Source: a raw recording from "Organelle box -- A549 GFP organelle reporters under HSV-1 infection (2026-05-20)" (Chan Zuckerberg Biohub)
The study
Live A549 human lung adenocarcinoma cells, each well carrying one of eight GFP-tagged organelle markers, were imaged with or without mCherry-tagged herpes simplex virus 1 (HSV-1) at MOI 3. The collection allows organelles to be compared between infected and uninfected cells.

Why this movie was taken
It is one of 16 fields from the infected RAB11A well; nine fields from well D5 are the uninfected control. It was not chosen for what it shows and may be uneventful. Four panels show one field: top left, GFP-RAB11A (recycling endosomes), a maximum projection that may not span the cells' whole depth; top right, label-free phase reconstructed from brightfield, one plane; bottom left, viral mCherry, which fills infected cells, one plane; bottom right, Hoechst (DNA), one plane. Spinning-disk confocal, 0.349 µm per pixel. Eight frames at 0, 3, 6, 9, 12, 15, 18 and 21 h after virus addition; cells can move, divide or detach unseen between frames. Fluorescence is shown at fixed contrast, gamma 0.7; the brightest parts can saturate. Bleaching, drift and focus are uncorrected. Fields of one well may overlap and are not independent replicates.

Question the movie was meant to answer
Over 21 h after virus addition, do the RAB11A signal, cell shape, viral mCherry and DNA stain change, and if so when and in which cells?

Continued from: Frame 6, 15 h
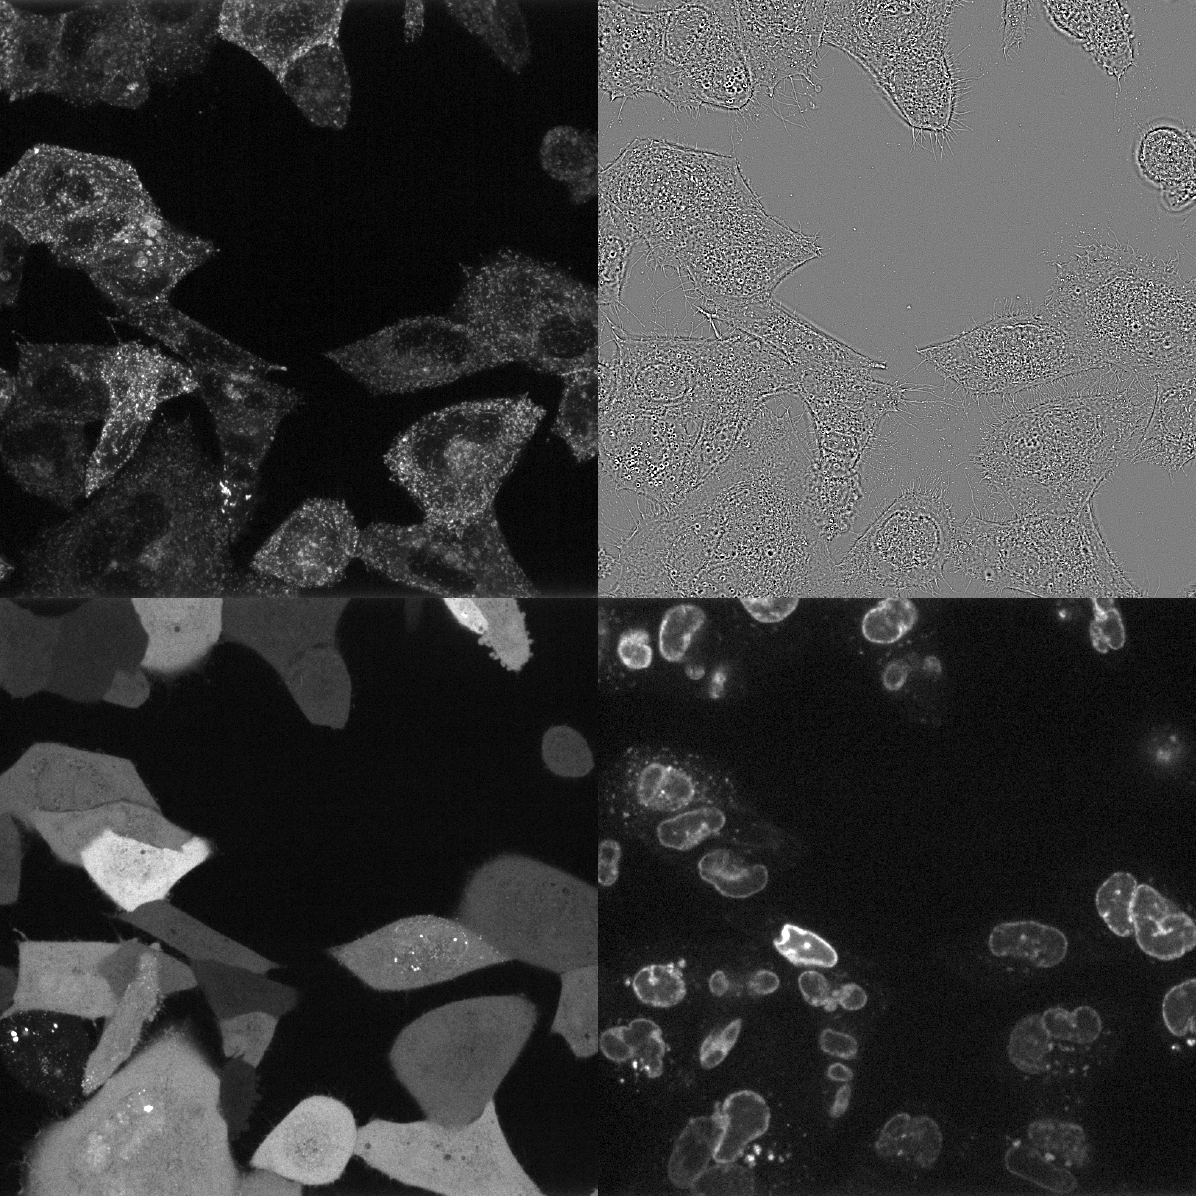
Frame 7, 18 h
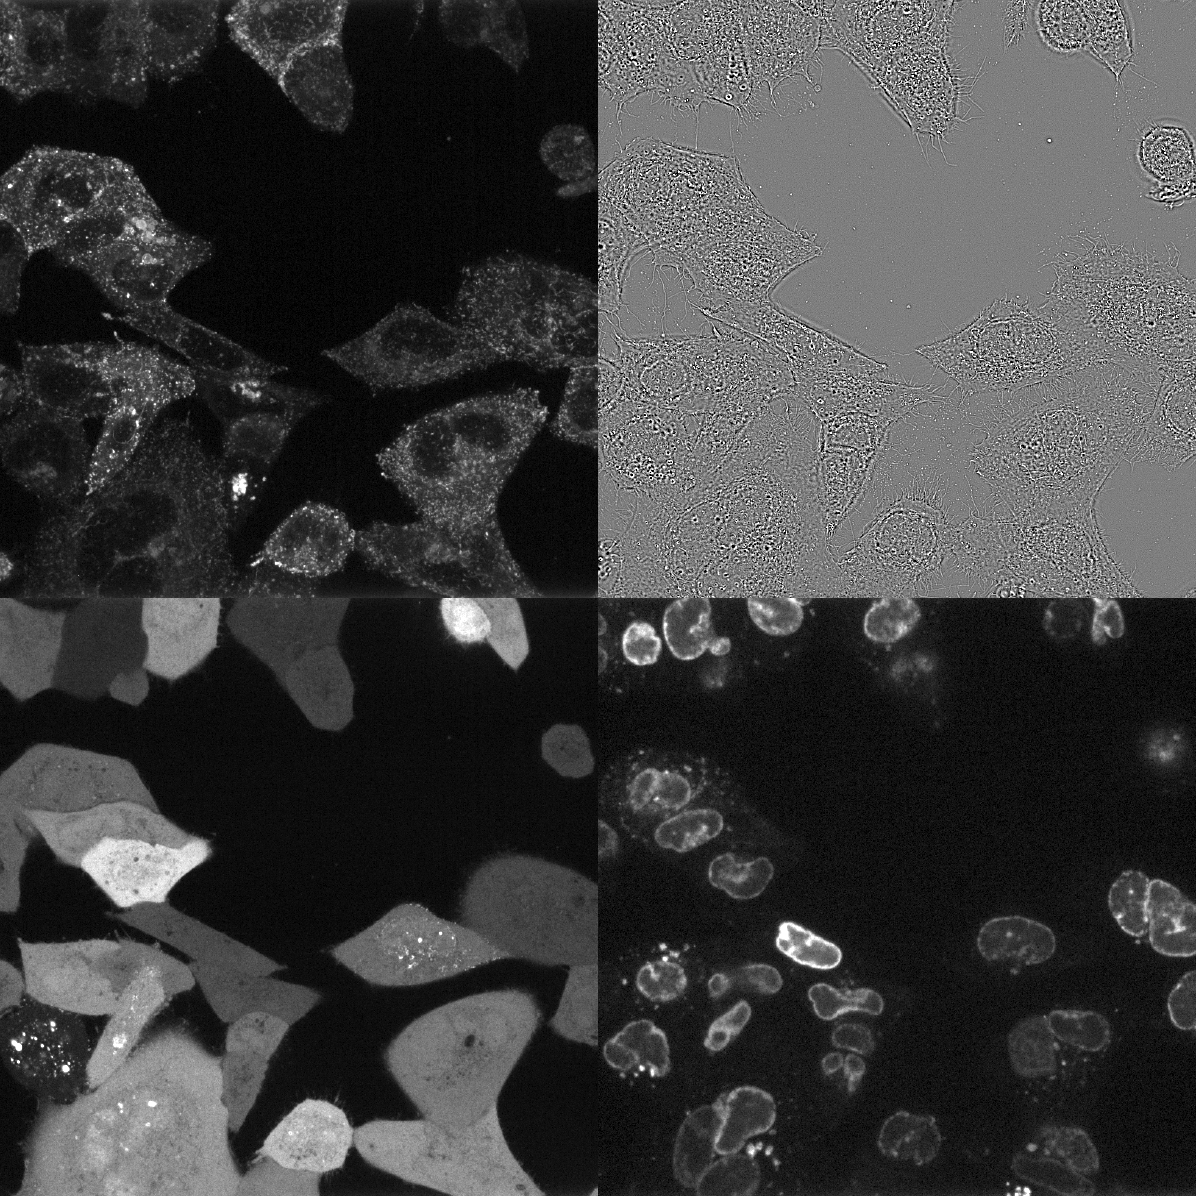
Infection is now in a phase of internal reorganisation more than new onset. mCherry still climbs in the lower-right cell, and small round voids excluding it appear there and in the brightest expressor. These are probably swollen vacuoles or endosomes. RAB11A does not clearly outline them, although in the cell above the brightest expressor one shallow void does coincide with a round RAB11A body.

RAB11A again proves mobile. The lower-right cell's juxtanuclear gathering has largely dispersed into scattered puncta. The brightest expressor still holds a few round bodies beside its nucleus, and those in the cell above have grown more conspicuous. The bright clumps at the sheet's tail persist and pack closer, as expected of stalled rather than cycling endosomes. The tail cell's mCherry has risen steeply and nearly caught up with its neighbour's, but a small step remains between them, which fits independent expression better than cell fusion.

The blebbing cell at the upper edge is smooth again, so the early death suggested at 15 h was premature, although its brighter neighbour has rounded. Most nuclei keep their hollow, rimmed form. In the lower-left cell both the diffuse reporter and the granules brighten further, and a bright mCherry clump forms in the spindle cell beside it, perhaps in lysosomes.

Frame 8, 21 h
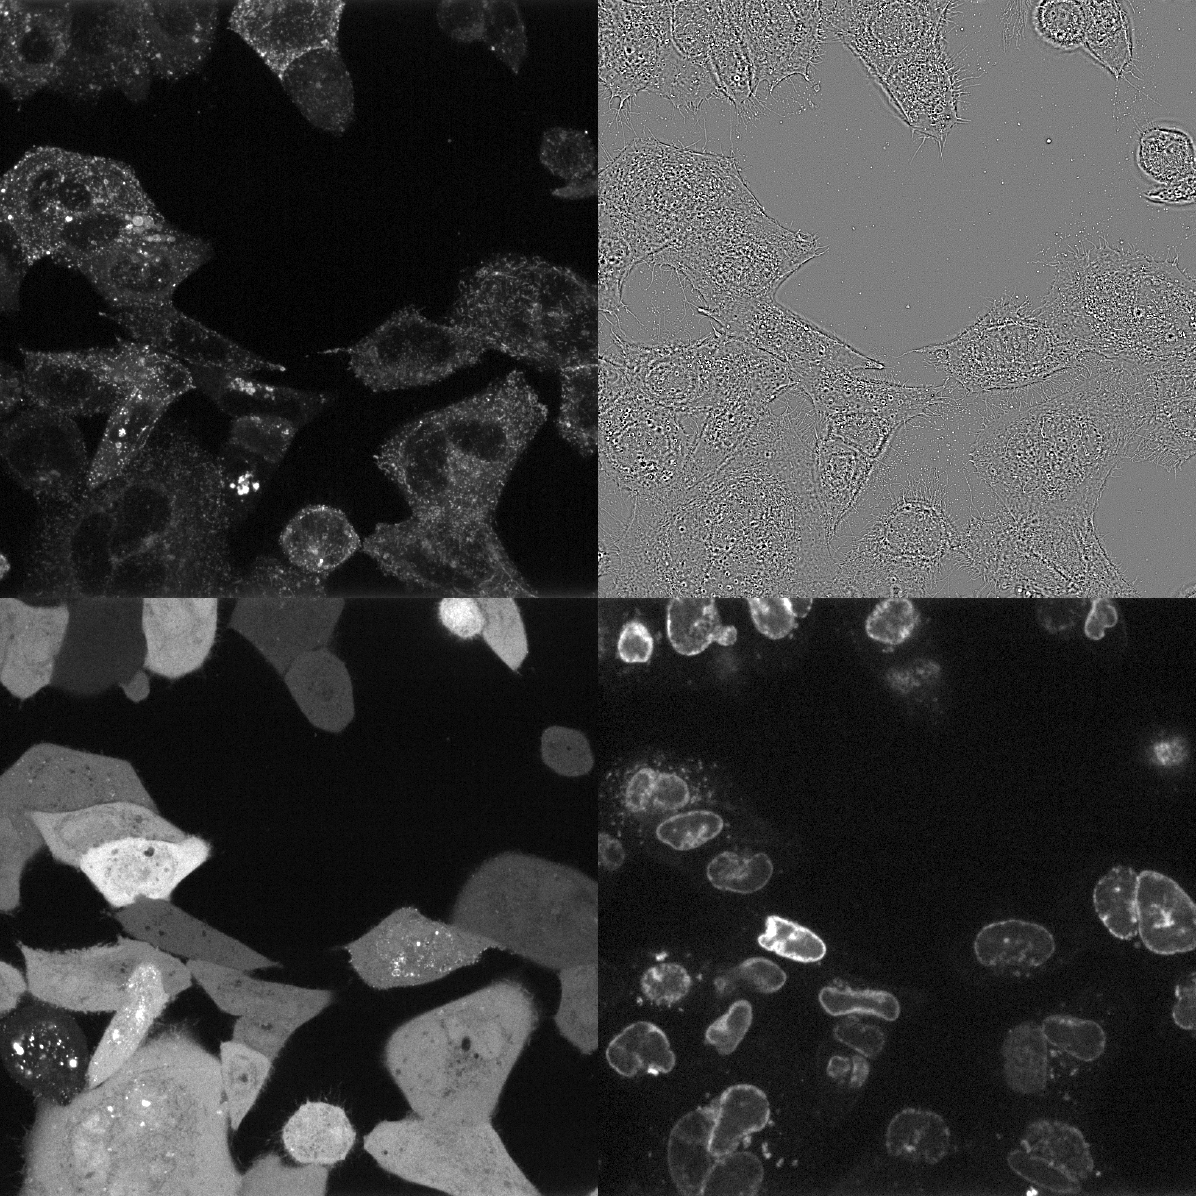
Infected cells keep remodelling their endosomes by 21 h, with little sign of mass death. In the cell above the brightest expressor, the largest round RAB11A body sits exactly on a void that excludes mCherry, now deeper than at 18 h, which favours a swollen endosome there. In the tail cell one void falls within the bright RAB11A clump, but most of the clump does not exclude mCherry. The void in the tail cell's neighbour and the largest ones in the brightest expressor and lower-right cell lack a clear RAB11A match, so these may be different vacuoles.

RAB11A has dimmed across the infected field, by roughly a quarter since 12 h. Uninfected cells hold level over the same hours, so bleaching alone is an unlikely cause; loss of new GFP-RAB11A under viral host shutoff is possible.

The tail cell's mCherry has overtaken its neighbour's, leaving a sharp step between them, so the two have not fused. The neighbour instead nearly matches the cell above it, probably by catch-up expression.

Contraction continues locally: the small bright cell at the bottom rounds, and the granular cell beside the gap withdraws its tip, leaving a thin fibre. Nuclei largely keep their rimmed, hollow form, and nearly all cells remain attached.

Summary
HSV-1 delivers its genome to the nucleus, where viral replication compartments can displace host chromatin. In other work, endocytic membranes, whose supply depends partly on RAB11, wrap new capsids. At 0 h these A549 cells are spread and reporter-negative, with scattered RAB11A puncta and mostly intact, textured nuclei. Viral mCherry is just detectable in two cells at 3 h and unmistakable by 6 h, when several nuclei already look hollowed. By 12 h nearly every cell expresses viral genes, at very different levels, and DNA rims around dark nuclear interiors are common. The sheet contracts until 9 h, then some cells respread. Uninfected sheets instead close their gaps and become almost confluent.

RAB11A follows no single course. It gathers beside nuclei and disperses in different cells between 6 and 18 h, then forms coarse bodies or clumps in a few cells from 15 to 21 h, while its overall signal falls. Most cells remain attached at 21 h, so infection has extensively remodelled nuclei without visible mass death.

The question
All four readouts change. mCherry starts in two cells at 3 h, is clear in several by 6 h and nearly universal by 12 h; most expressors are brighter by 21 h. DNA shifts from textured nuclei at 0 h to hollow, rimmed ones, first in a few cells at 6 h and widely by 12 h. Cell-covered area falls from about 0.73 of the field at 0 h to 0.63 at 9 h, including in cells without detectable reporter, then partly recovers. RAB11A changes are cell-specific: juxtanuclear gathering in the pointed cell at 6–9 h, and bright tail-cell clumps at 15–21 h. Mean RAB11A signal over the cells drops about a quarter from 12 to 21 h.

Three uninfected fields show no mCherry, no widespread nuclear rims, no sheet retraction and no late RAB11A dimming. A second infected field also contracts, forms rimmed nuclei, dims and gains coarse RAB11A bodies. Infection is therefore the likely cause, though each condition is one well. Juxtanuclear RAB11A clusters also occur in uninfected cells, so transient gathering is the weakest link.

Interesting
1. Nuclear remodelling is uncoupled from reporter level. The thin cell with the brightest nucleus has rimmed DNA at 12–21 h but comparatively weak mCherry, and the lower-left cell's nucleus hollows before its diffuse reporter appears at 15 h. Replication compartments may grow while reporter expression stays low; hollowing is clear, its cause probable. Stain for ICP8 and viral DNA, with and without a viral polymerase inhibitor.

2. Late RAB11A bodies become coarse while the total signal falls. One large body coincides with an mCherry-excluding void at 18–21 h, but most voids have no RAB11A match, so swelling is supported in only one or two cells. Endosomes may swell or stall through diverted membrane traffic, and the dimming may reflect viral host shutoff, in which mRNAs are degraded and host transcription falls [PMC7925104]. Confidence is moderate for dimming and low for swelling, because RAB11A is a projection and mCherry one plane. Test with matched z-stacks, transferrin recycling, electron microscopy and a vhs-deficient virus.

3. Early contraction begins before detectable reporter in some cells and is only partly reversible. The pair at the top respread by 12 h, but the compact upper-left cell never did: it gained mCherry by 12 h and remained small beside its neighbours to 21 h. Virus entry or early viral proteins could loosen adhesion. Retraction is certain and absent from uninfected fields; which viral step causes it is unknown. Compare UV-inactivated virus with frequent imaging and an adhesion marker.

